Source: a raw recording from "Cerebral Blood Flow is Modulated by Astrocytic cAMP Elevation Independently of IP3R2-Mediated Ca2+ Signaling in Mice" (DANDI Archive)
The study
The authors ask whether a rise in astrocyte cAMP changes the diameter of brain blood vessels, and whether this needs calcium release through IP3 receptor type 2 (IP3R2). bPAC, a bacterial enzyme that makes cAMP under blue light, was expressed in mouse cortical astrocytes by AAV.

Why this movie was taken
It is one of many recordings; control mice, IP3R2 knockouts, startle and whisker stimulation serve as comparisons. This is an awake IP3R2 wild-type female, about 15 weeks old, with bPAC. Somatosensory cortex is seen from above with a one-photon macroscope. Albumin-mScarlet labels plasma; astrocytes, cAMP and calcium are not shown. Left: fluorescence. Right: smoothed brightness change from the first 14 s (grey none, white +5%, black -5%). Bright lines along both walls mean widening, dark lines narrowing, one of each movement. Blue light is on at 14.2-15.2 s; its leak into the camera can dim all vessels then. Clip 0-89.4 s, 150 frames about 0.6 s apart, each averaging three raw frames, excerpted from a longer recording. Sideways shifts were corrected and broad brightness changes divided out, so uniform changes are lost. Scale not recorded; view may be rotated or mirrored.

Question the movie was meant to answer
Do surface vessels change in diameter or brightness around the blue-light pulse, and if so which, in what direction, when and for how long?

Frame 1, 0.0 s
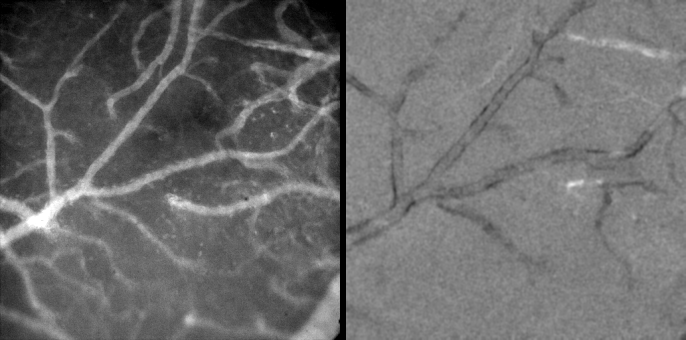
This is the surface vascular network of an awake mouse's somatosensory cortex. Pial arteries feed arterioles that dive into the tissue, and veins collect the returning blood. Smooth muscle sets arterial calibre, and in awake cortex it drifts slowly with vasomotion, arousal and local activity. Veins change less and more slowly. Astrocyte endfeet wrap the vessels inside the cortex, where they can influence smooth muscle and pericytes. The coming blue pulse will make bPAC raise astrocyte cAMP, testing whether that alone shifts vessel calibre. Because this animal has IP3R2, its astrocyte calcium release should be intact.

The system is at rest, 14 s before the light, but its tone is not fixed. The long branching tree is slightly narrower than its own pre-light average: dark lines run along both walls of the two main limbs and their shared trunk, and several side branches are also dark. Such coordinated constriction suggests an arterial tree, although the plasma label cannot prove it. One vessel on the far side of the tree is brighter along its length, probably from more plasma or a local calibre difference. The wide vessel at the field's corner, probably a vein, shows no clear change. Any response must exceed this spontaneous variation.

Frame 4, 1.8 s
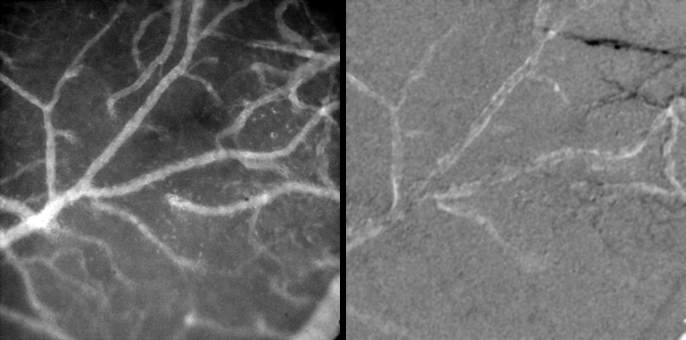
The arterial-looking tree has swung from narrower to wider than its pre-light average, with the blue light still more than 12 s away, so bPAC-made cAMP cannot be the cause. Its walls are still dark at 0.6 s. By 1.2 s several side branches and outer limbs have turned bright while the shared trunk still lags. By 1.8 s bright lines follow both walls of the long limb, and most branches have brightened. Smooth muscle is probably relaxing across the connected tree, as in vasomotion or a brief arousal. In awake mice, small body movements are often followed by pial dilation within a second or two, and the tissue's new rough texture suggests slight brain motion here.

The far-side vessel does the opposite, going from bright to strongly dark, and thin vessels near it also darken. They may be veins losing calibre or plasma signal, but motion or a focus shift could contribute, so that change is less secure than the tree's dilation.

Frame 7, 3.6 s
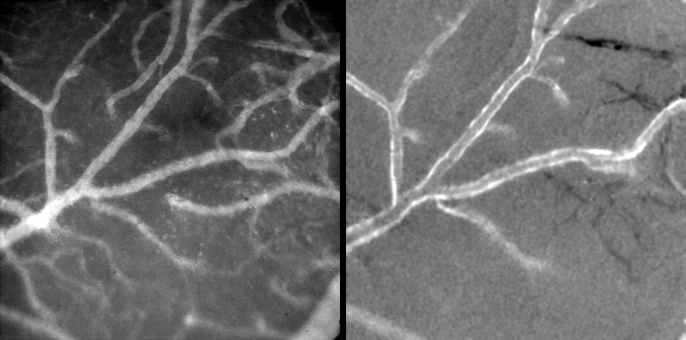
The arterial-looking tree keeps dilating, and the shared trunk that lagged at 1.8 s has now joined in. By 3.0 s, paired bright lines edge the trunk and both main limbs, and they strengthen slightly by 3.6 s. Side branches brighten across their full width out to where they fade from view, perhaps where arterioles dive into the cortex. Motion would brighten one wall and darken the other; here both walls brighten, and dilation grows as the rough tissue texture fades, so this is a real calibre change.

Smooth muscle is probably relaxing along the whole tree, coordinated by a shared neural or arousal signal, perhaps with electrical spread through endothelium. Neighbouring vessels of similar width stay nearly unchanged, which fits veins and strengthens the tree's arterial identity. The far-side vessel remains dark, and more thin vessels have darkened beneath the lower limb; venous compression, lost plasma signal or a focus shift could explain this. All of this precedes the light by over 10 s, so it is spontaneous.

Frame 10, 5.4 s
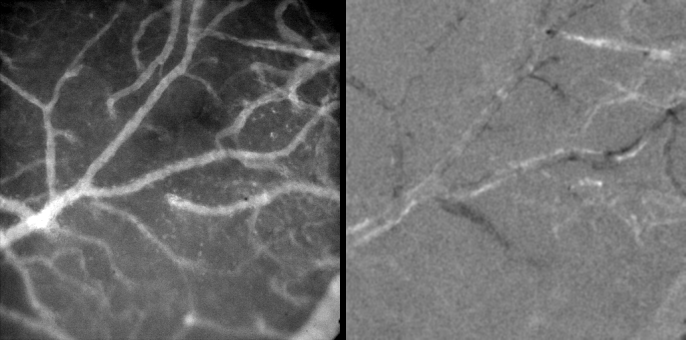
The arterial-looking tree has re-constricted, ending a spontaneous dilation that lasted about 4 s. Both walls stay brightly lined at 4.2 s, fade at 4.8 s and are near baseline by 5.4 s. Small side branches are already dark, slightly narrower than their pre-light average, while the shared trunk keeps faint bright edges. The branches therefore lead and the trunk lags, as they did during dilation. Smooth muscle is probably regaining tone first in the smaller branches, perhaps as a brief arousal or vasomotor signal fades. At the bend of the lower limb, one wall is bright and the other dark, so the vessel has mostly shifted sideways there.

The far-side vessel and nearby thin vessels have reversed from dark to bright. Their recovery begins by 4.2 s, while the arteries are still wide, which weakens simple compression as the cause. Venous refilling after raised flow could explain it, but so could a focus shift. The light is still almost 9 s away.

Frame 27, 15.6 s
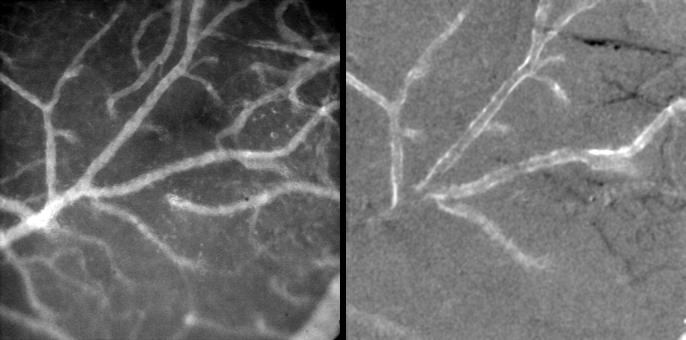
The arterial-looking tree dilates strongly just after the blue pulse, about 1 s after the light came on. Before that it overshoots: both limbs and the side branches narrow from 6.0 s, with the limbs about 10% below their pre-light mean at 7.8 s. They are near baseline at 9.0 s and narrow again through 12.6 s. A faint widening at 13.8 s is lost again at 14.4 s, so no clear turn precedes the light. At 15.0 s the tree is still near baseline, but the tissue turns rough and the far-side and nearby thin vessels darken. By 15.6 s both limbs and their side branches are about 10% wider, while the shared trunk lags.

Signs of movement also accompanied the start of the spontaneous wave at 1.8 s. The light probably startled the mouse, since brief body movements alone dilate arteries in awake cortex (PMC8802326). bPAC could have strengthened the wave, but a cAMP effect cannot be separated yet. Persistence beyond the earlier roughly 4 s would be more informative.

At 7.2 s a thin looping vessel and another thin segment brighten across their full width as the far-side vessel dims, then fade by 9.0 s. They probably carried a brief plasma-rich stretch with few red cells, which normally displace the label.

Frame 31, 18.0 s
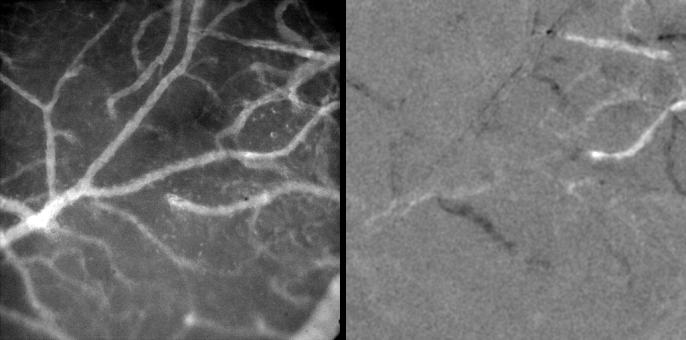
The arterial-looking tree has finished its dilation about 3 s after the light, so this wave was no longer than the spontaneous one and gives no evidence yet of a sustained cAMP effect. It is also smaller: the limbs peak about 14% wide at 16.2 s, against 17-19% before the light. Both walls stay brightly lined through 16.8 s as the shared trunk joins in, fade by 17.4 s and are near baseline at 18.0 s. Smooth muscle is probably regaining tone, with branches again leading: one lower side branch is already dark while the trunk keeps faint bright edges.

The lower limb beyond its bend behaves differently. It brightens across its full width, ending abruptly at the bend, and outlasts the dilation. Plasma-rich blood with fewer red cells probably passed through; two streams may meet there and leave by the adjoining branch, which also brightens.

The far-side vessel turns from dark to bright while the arteries are still wide, again arguing against simple compression.

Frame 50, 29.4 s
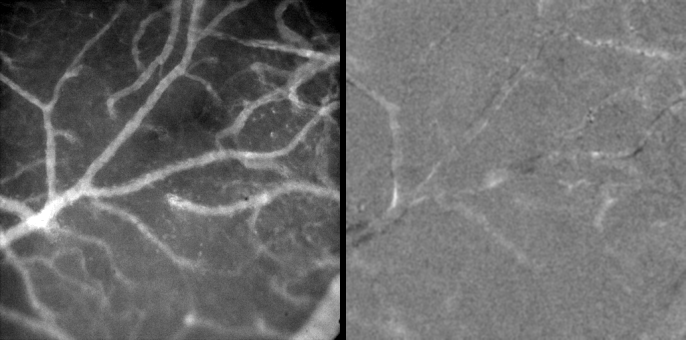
The arterial-looking tree overshoots into narrowing straight after the light-timed wave, then makes only weak swings instead of holding a wider calibre. At 18.6 s the limbs and side branches are about 5-7% below baseline, much as after the spontaneous wave, and they recover by 19.8 s. The limbs widen about 4-6% at 24.6-25.2 s, relax by 25.8 s, and widen about 7% at 27.6 s, less than half the size of the large waves. By 29.4 s most are near baseline, though the left and lower side branches stay faintly wide while the shared trunk narrows, so the trunk does not always lag. Smooth muscle is probably following weak vasomotion or arousal; a small cAMP-driven bias toward dilation remains possible but unproven.

At 19.2 s, with the arteries narrow, the thin looping vessel again lights up across its full width and the far-side vessel dims, as at 7.2 s. A thin branch beneath the lower limb brightens along its length by 19.8 s and darkens by 21.6 s, probably plasma-rich then red-cell-rich blood. The dark stream continues along one wall of its larger neighbour, suggesting a tributary draining into a vein. The far-side vessel stays bright through both weak dilations, when the tissue shows no new roughness, so its darkening may depend on movement more than on arterial calibre.

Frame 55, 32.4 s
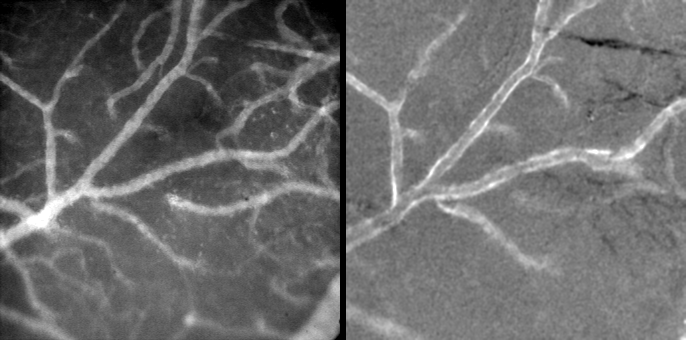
The arterial-looking tree launches a fast, coordinated dilation about 17 s after the blue pulse. It stays near baseline through 30.6 s, with the upper limb only faintly wide. Both limbs and the lower side branch begin to brighten at 31.2 s, and by 32.4 s strong paired bright lines edge both limbs and the shared trunk. The trunk again joins last. Smooth muscle is probably relaxing together across the tree, as after a brief arousal or movement. The abrupt onset and familiar order resemble the pre-light wave at 1.8-3.6 s, so bPAC is not needed to explain it, though cAMP could have made the arteries more responsive.

The far-side vessel flips from bright to strongly dark by 31.8 s, and thin vessels near it darken too, so its opposition returns with this large dilation. Venous narrowing or lost plasma signal is possible, but so is a movement-related focus shift. The broad vessel beneath the lower limb changes little, which fits a vein.

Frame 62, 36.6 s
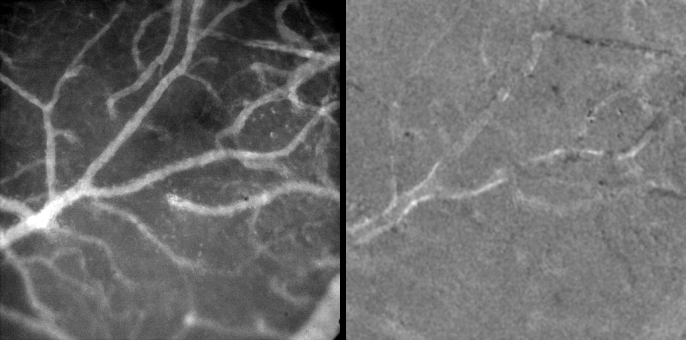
The arterial-looking tree completes its large dilation and re-constricts, so even about 20 s after the light it still cycles rather than settling at a wider calibre. Its bright paired walls strengthen through 34.8-35.4 s, when the limbs are about 20% wide, fade at 36.0 s and are nearly gone by 36.6 s. The wave lasts about 5 s, slightly longer than the pre-light one, with a fast recovery. Smooth muscle is probably regaining tone across the tree, again earlier in the side branches than in the trunk, which keeps faint bright edges. The lower limb retains mostly one bright wall, suggesting a small sideways displacement as well as residual widening. A vessel beyond the trunk brightens and fades with the tree, so it may be arterial too.

The far-side vessel loses most of its darkness at 33.0 s, regains it from 33.6 s, fades again at 36.0 s while the arteries remain wide, and is still faintly dark at 36.6 s. It loses brightness across its full width, so a sideways shift alone cannot explain it; blood squeezed out by movement or a focus shift fits better than a passive response to arterial calibre.

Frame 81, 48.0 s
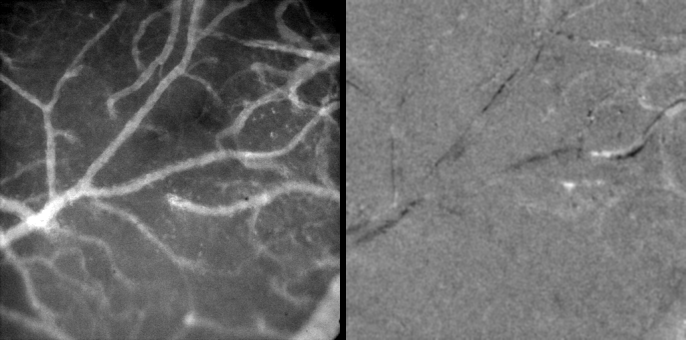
The arterial-looking tree overshoots into narrowing after its large dilation, and by 24-34 s after the light it shows no sustained widening. At 38.4 s both limbs and the left branches are strongly dark, the lower side branch less so and the trunk only faintly; smooth muscle probably rebounds, as in vasomotion or falling arousal. The limbs are near baseline by 39.6 s but narrow sharply once more at 42.6 s. Small swings then follow about every 2 s, faster than classical vasomotion, so breathing may contribute. The trunk behaves differently and stays roughly 3-5% narrow from 42.6 s through 48.0 s, the opposite of a held dilation, though some dark lines follow only one wall and may include sideways shift.

Beyond the lower limb's bend, a bright stripe grows from 42.0 to 46.2 s, again ending at the bend, and thins by 48.0 s. Plasma-rich blood probably flows beside red-cell-rich blood there, perhaps along a collateral supplied from the other end, though displacement could contribute.

The far-side vessel is bright from 37.2 s and stays so through these swings.

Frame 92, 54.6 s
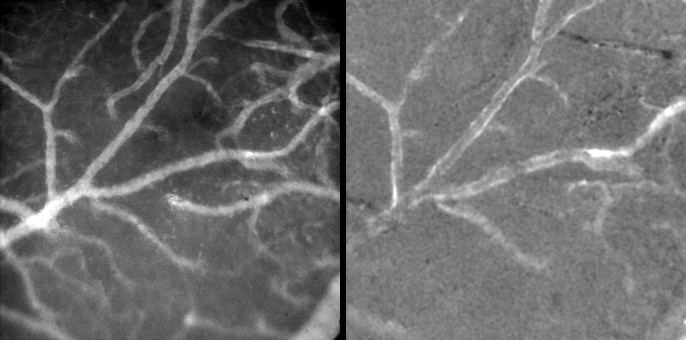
The arterial-looking tree launches another fast, coordinated dilation about 40 s after the light. Before it the trunk stays about 4-6% narrow while the limbs swing near baseline; the upper limb and left vertical branch show faint brightening by 53.4 s, and by 54.6 s both limbs and most side branches are clearly widened, the limbs by about 10%. The shared trunk has only just lost its dark lines, so it lags again. Smooth muscle is probably relaxing through arousal or vasomotion; the late, abrupt onset and familiar order do not require cAMP.

Beyond the lower limb's bend, the bright stripe strengthens and fluctuates from 49.2 to 53.4 s while the limb before the bend stays narrow or near baseline. This favours a separate plasma-rich stream, perhaps pulsing as flow balance shifts, over calibre change alone. At 54.6 s brightness fills this segment and the adjoining branch also brightens, consistent with streams meeting there, though dilation now contributes.

The far-side vessel stays bright until 53.4 s, then turns dark with the dilation. Its opposition recurs with large waves, but a focus shift remains possible.

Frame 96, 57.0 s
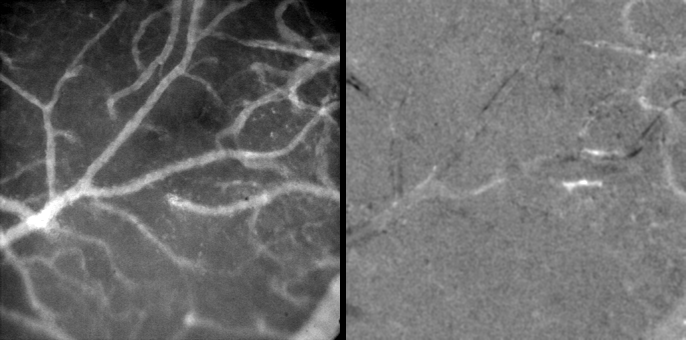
The arterial-looking tree ends its dilation about 42 s after the light, with no sustained widening. At 55.2 s paired bright walls run along both limbs, about 15% wide, and the trunk has joined late and weakly. Side branches fade by 55.8 s and the limbs by 56.4 s. At 57.0 s the upper limb, left branch and the trunk away from the fork are slightly dark, and only the fork itself and the start of the lower limb stay faintly bright. Smooth muscle is probably regaining tone after only about 3 s, this time almost together in branches and trunk.

Beyond the lower limb's bend, full-width brightness resolves into paired walls at 55.2 s, then turns mostly dark by 57.0 s. The plasma-rich stream has probably cleared as the vessel narrowed, although residual one-sided brightness at the bend suggests displacement too.

A short thin segment beneath this limb instead keeps brightening as the tree constricts, probably holding red-cell-poor plasma as flow falls. The far-side vessel turns from dark to bright and nearby vessels brighten late, which could be delayed venous refilling or a focus shift.

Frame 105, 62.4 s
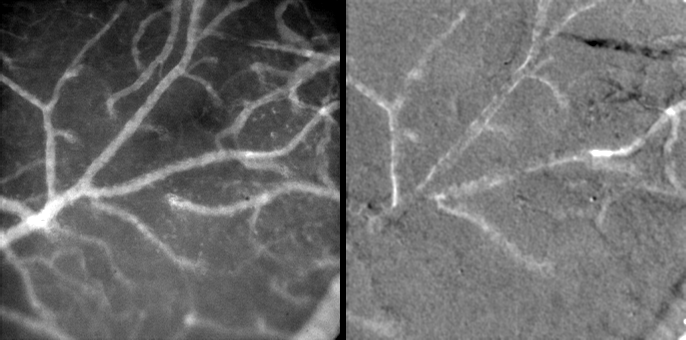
The arterial-looking tree narrows, rebounds and begins another coordinated dilation about 47 s after the light, so its smooth muscle is still cycling. Both limbs and most side branches are strongly dark at 57.6 s, but the upper limb, left branch and lower side branch are faintly wide by 58.8 s. Small swings follow until 62.4 s, when both limbs and side branches widen together. The trunk, dark through 60.0 s, again lags. Movement or arousal explains this without cAMP: the tissue turns rough and the far-side vessel begins to darken at 61.8 s, just before the arteries widen.

Beyond the lower limb's bend, the vessel turns from dark to bright across its width by 60.0 s while the limb before the bend stays slightly dark. Plasma-rich blood probably enters again from the far end, strengthening the idea of meeting streams.

The short thin segment stays bright through the small swings and loses its signal by 62.4 s, as if red cells re-entered when flow rose; this fits a brief stall. The far-side vessel is then strongly dark, which could be blood squeezed from a vein or a focus shift as the brain moved.

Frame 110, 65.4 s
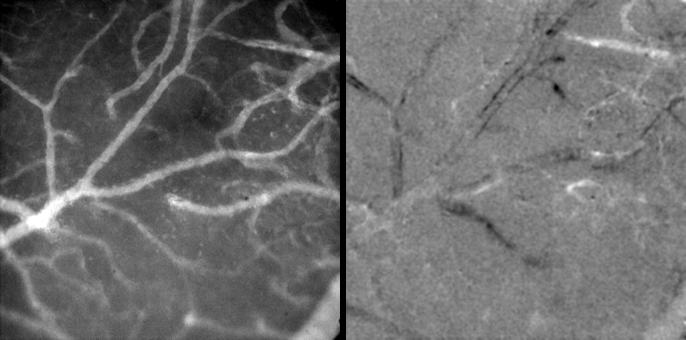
The arterial-looking tree completes another brief dilation, about 48-50 s after the light, and again fails to hold it. Both limbs and the side branches widen strongly by 63.0 s, the trunk joins fully at 63.6 s, and everything fades by 64.8 s. At 65.4 s the upper limb and side branches are already dark, most sharply near the ends of two small branches where arterioles may dive, while the trunk is near baseline. Smooth muscle is probably regaining tone branches first, as in the pre-light wave.

Beyond the lower limb's bend, brightness fills the whole width from 63.0 to 64.2 s and the adjoining branch brightens too, so plasma-rich inflow probably adds to widening. It then shrinks to a thin stripe.

The short thin segment brightens again as the arteries narrow, supporting a stall when flow falls. The far-side vessel turns bright at 63.6 s, near peak dilation, just as the rough tissue texture fades; venous refilling and a focus shift both remain possible.

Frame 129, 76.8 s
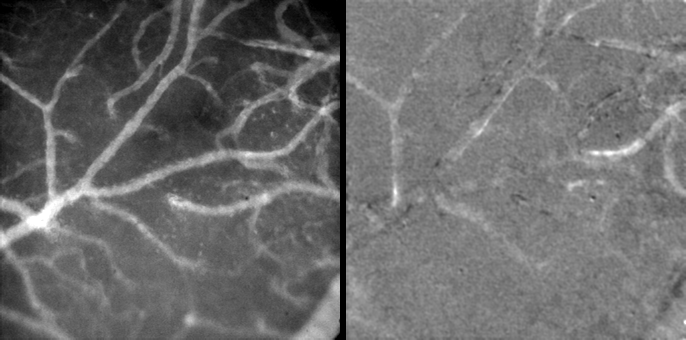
The arterial-looking tree overshoots into narrowing twice, then recovers to weak fluctuations with no sustained widening about a minute after the light. Limbs and side branches are narrow at 66.0 s, side branches recover briefly at 66.6 s, and by 67.8 s both limbs are about 8% narrow again with the trunk mildly so. Most of this relaxes by 69.0 s. Mild widening of the upper limb and left branch at 72.0-73.2 s gives way to a dip at 75.6-76.2 s and returns at 76.8 s with the lower side branch. Smooth muscle is probably still cycling through vasomotion or low-level arousal.

At 66.0-66.6 s, during the first overshoot, the thin looping vessel lights up along its whole length, the far-side vessel dims and a thin branch beneath the lower limb brightens, as after the waves near 4 and 16 s. A plasma-rich stretch probably enters the loop as flow is redistributed among narrowed arteries.

Beyond the lower limb's bend, narrowing gives way to full-width brightness by 68.4 s, while the limb before the bend stays slightly dark. A dark stripe beside the bright one at 75.0 s suggests red-cell-rich and plasma-rich streams side by side, though displacement could contribute; brightness refills most of the segment by 76.8 s.

The short thin segment stays bright through these weak dilations, so any stall there does not closely track arterial calibre. The far-side vessel's brightness weakens.

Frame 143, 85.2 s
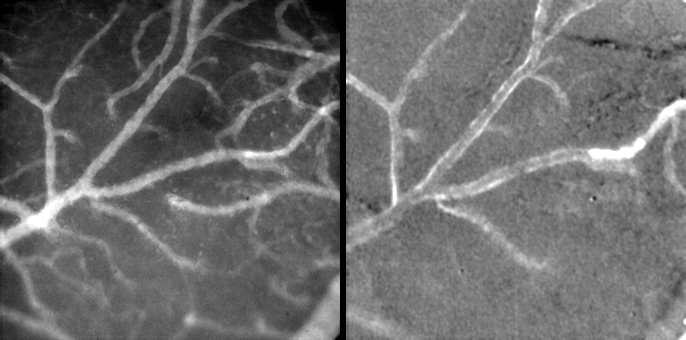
The arterial-looking tree fluctuates weakly, then dilates strongly about 70 s after the light. It is mildly narrow at 78.0 and 79.8 s, partly recovers at 81.0 s and narrows again at 82.2 s. The limbs are faintly wide at 83.4-84.0 s, and by 85.2 s both limbs and the side branches are strongly widened. The trunk has widened by about half as much, and any lag on this rise is small. Smooth muscle is probably relaxing in another arousal or vasomotor wave; its lateness gives no support for a direct cAMP effect.

Beyond the lower limb's bend, the side-by-side bright and dark streams fade by 84.0 s. The lower part of the looping vessel, which meets the segment at its far junction, then brightens, with a short bright stub entering the segment, and by 85.2 s brightness fills it to the bend and the adjoining branch. This sequence supports plasma-rich inflow from the far end, with dilation adding to it.

The short thin segment loses its brightness and the far-side vessel darkens by 84.0 s, before strong dilation. Arterial compression is therefore unlikely; altered flow, blood displaced by movement or a focus shift fits better.

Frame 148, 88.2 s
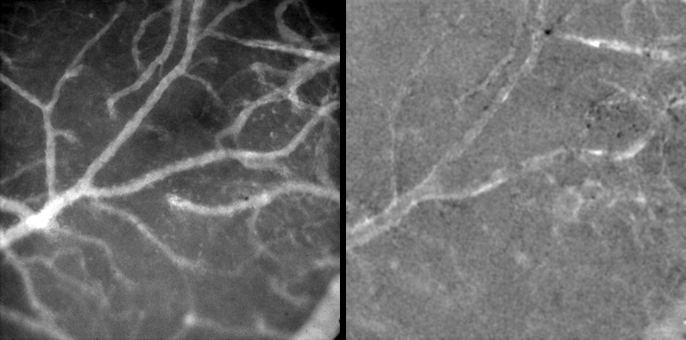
The arterial-looking tree completes one more dilation and drops it abruptly about 73 s after the light. Paired bright walls hold along both limbs through 87.0 s, and the lagging trunk joins by 86.4-87.0 s. Most widening remains at 87.6 s, but by 88.2 s the limbs are only faintly wide and the side branches are near baseline, while the trunk keeps its bright edges. Smooth muscle is probably regaining tone after roughly 4 s, branches first, much as in the pre-light wave. This recording therefore shows recurrent vasomotion or arousal, with no clear sustained cAMP effect, though a small change in wave size or rate cannot be excluded.

Beyond the lower limb's bend, full-width brightness narrows at 87.6 s to patches by 88.2 s, as the adjoining branch fades. Plasma-rich inflow probably wanes with the dilation.

The far-side vessel recovers steadily from 86.4 s and is strongly bright by 88.2 s, beginning while the arteries are wide. Delayed venous refilling fits, but a focus shift remains possible.

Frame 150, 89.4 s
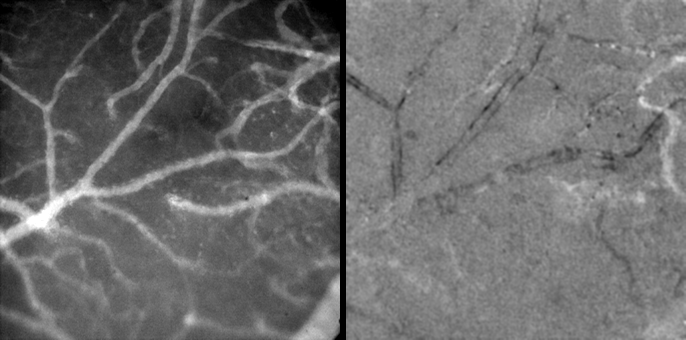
The arterial-looking tree overshoots from dilation into narrowing within about a second, as it did after earlier waves. At 88.8 s the upper limb, left branches and lower side branch already have dark walls. By 89.4 s the lower limb has followed and the lower side branch has recovered, while the trunk only returns near baseline. Smooth muscle is probably rebounding in branch-first order, so the clip ends about 74 s after the light with tone still cycling and no sustained cAMP effect evident.

The far-side vessel stays bright through 88.8 s, then loses most of its brightness by 89.4 s, just as the thin looping vessel that it appears to join lights up across its full width. The same pairing followed the waves near 4, 16 and 63 s, each time with the arteries narrowed or rebounding. A plasma-rich stretch probably enters the loop as flow is redistributed, which weakens a focus shift as the sole explanation. Beyond the lower limb's bend, the segment darkens, so plasma-rich inflow has probably stopped there as it narrows. A thin branch beneath that limb also darkens, perhaps carrying more red cells.

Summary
Smooth muscle sets the calibre of pial arteries, whereas veins mostly collect blood and change less. The branching tree is probably arterial because its two limbs, side branches and trunk repeatedly widen and narrow together, while a similarly wide neighbour varies by only a few percent. It widens spontaneously from about 1.2 to 4.8 s (limbs 17-19%), then narrows by up to about 10% at 6.0-7.8 s. It is near baseline at 15.0 s, about 14% wide at 16.2 s, near baseline at 18.0 s and narrow at 18.6 s. Weak swings of about 4-7% follow near 25 and 27.6 s. Further large waves occur at about 32-36 s (the largest, about 20%), 54.6-56, 63-64.2 and 85-88 s, each ending in narrowing. The trunk is mildly narrow, about 3-6%, from 42.6 to 52 s. Movement or arousal probably drives the large waves, because rougher tissue texture often accompanies or precedes them, but behaviour was not measured. A far-side vessel often darkens just before the tree widens, and plasma brightness varies in several thinner vessels, probably through changing red-cell content.

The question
Partly. The arterial-looking tree widens about 1 s after the light comes on, peaks at 16.2 s and is near baseline by 18.0 s; a similarly wide neighbour does not respond. A faint widening at 13.8 s was lost by 14.4 s, so this dilation is probably linked to the pulse, although equal or larger waves arise without light. Tissue roughness and far-side darkening at 15.0 s suggest a startle movement, and brief movements alone dilate cortical arteries in awake mice (PMC8802326). Two IP3R2-knockout recordings from this dataset show a similar wave, about 11-18% in their best-measured arteries at 15.6-17.4 s, then narrowing. Such an early wave therefore does not need IP3R2. No sustained widening is evident through 89.4 s. The wave at 32-36 s is the largest but resembles spontaneous ones, so a delayed cAMP contribution, or a small change in wave size or rate, cannot be excluded. Repeated trials, light-only controls without bPAC and movement tracking are needed.

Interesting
The shared trunk widens by about half as much as the limbs and runs about 0.4 s behind the upper limb overall, though the lag is small at 56-57 and 85 s. Dilation may spread upstream, as in sensory responses of awake mouse pial arteries (PMC7481125), or the trunk may simply be slower. I am moderately sure, since one frame lasts 0.6 s. Faster diameter traces, with gap-junction block, could test this.

Beyond the lower limb's bend, brightness repeatedly stops at the bend and sometimes forms a stripe (16.8-18.0, 42-53, 60.0, 75 s). Plasma-rich blood may enter from the far end through a collateral and meet another stream; at 84.0-85.2 s brightness enters from that end. I am moderately sure, since displacement and dilation contribute. Red-cell tracking would show flow direction.

The far-side vessel darkens across its full width as the tissue roughens, about one frame before large dilations, and recovers before they end. Large draining veins lose blood early at locomotion onset, before arteries fill (PMC11931294), so a movement-linked venous loss is possible, but confidence is low because focus may shift. After four waves (7.2, 19.2, 66.6 and 89.4 s) it dims again as a connected-looking loop lights up, probably flow redistribution. Two-photon line scans with focus and movement tracking would help.

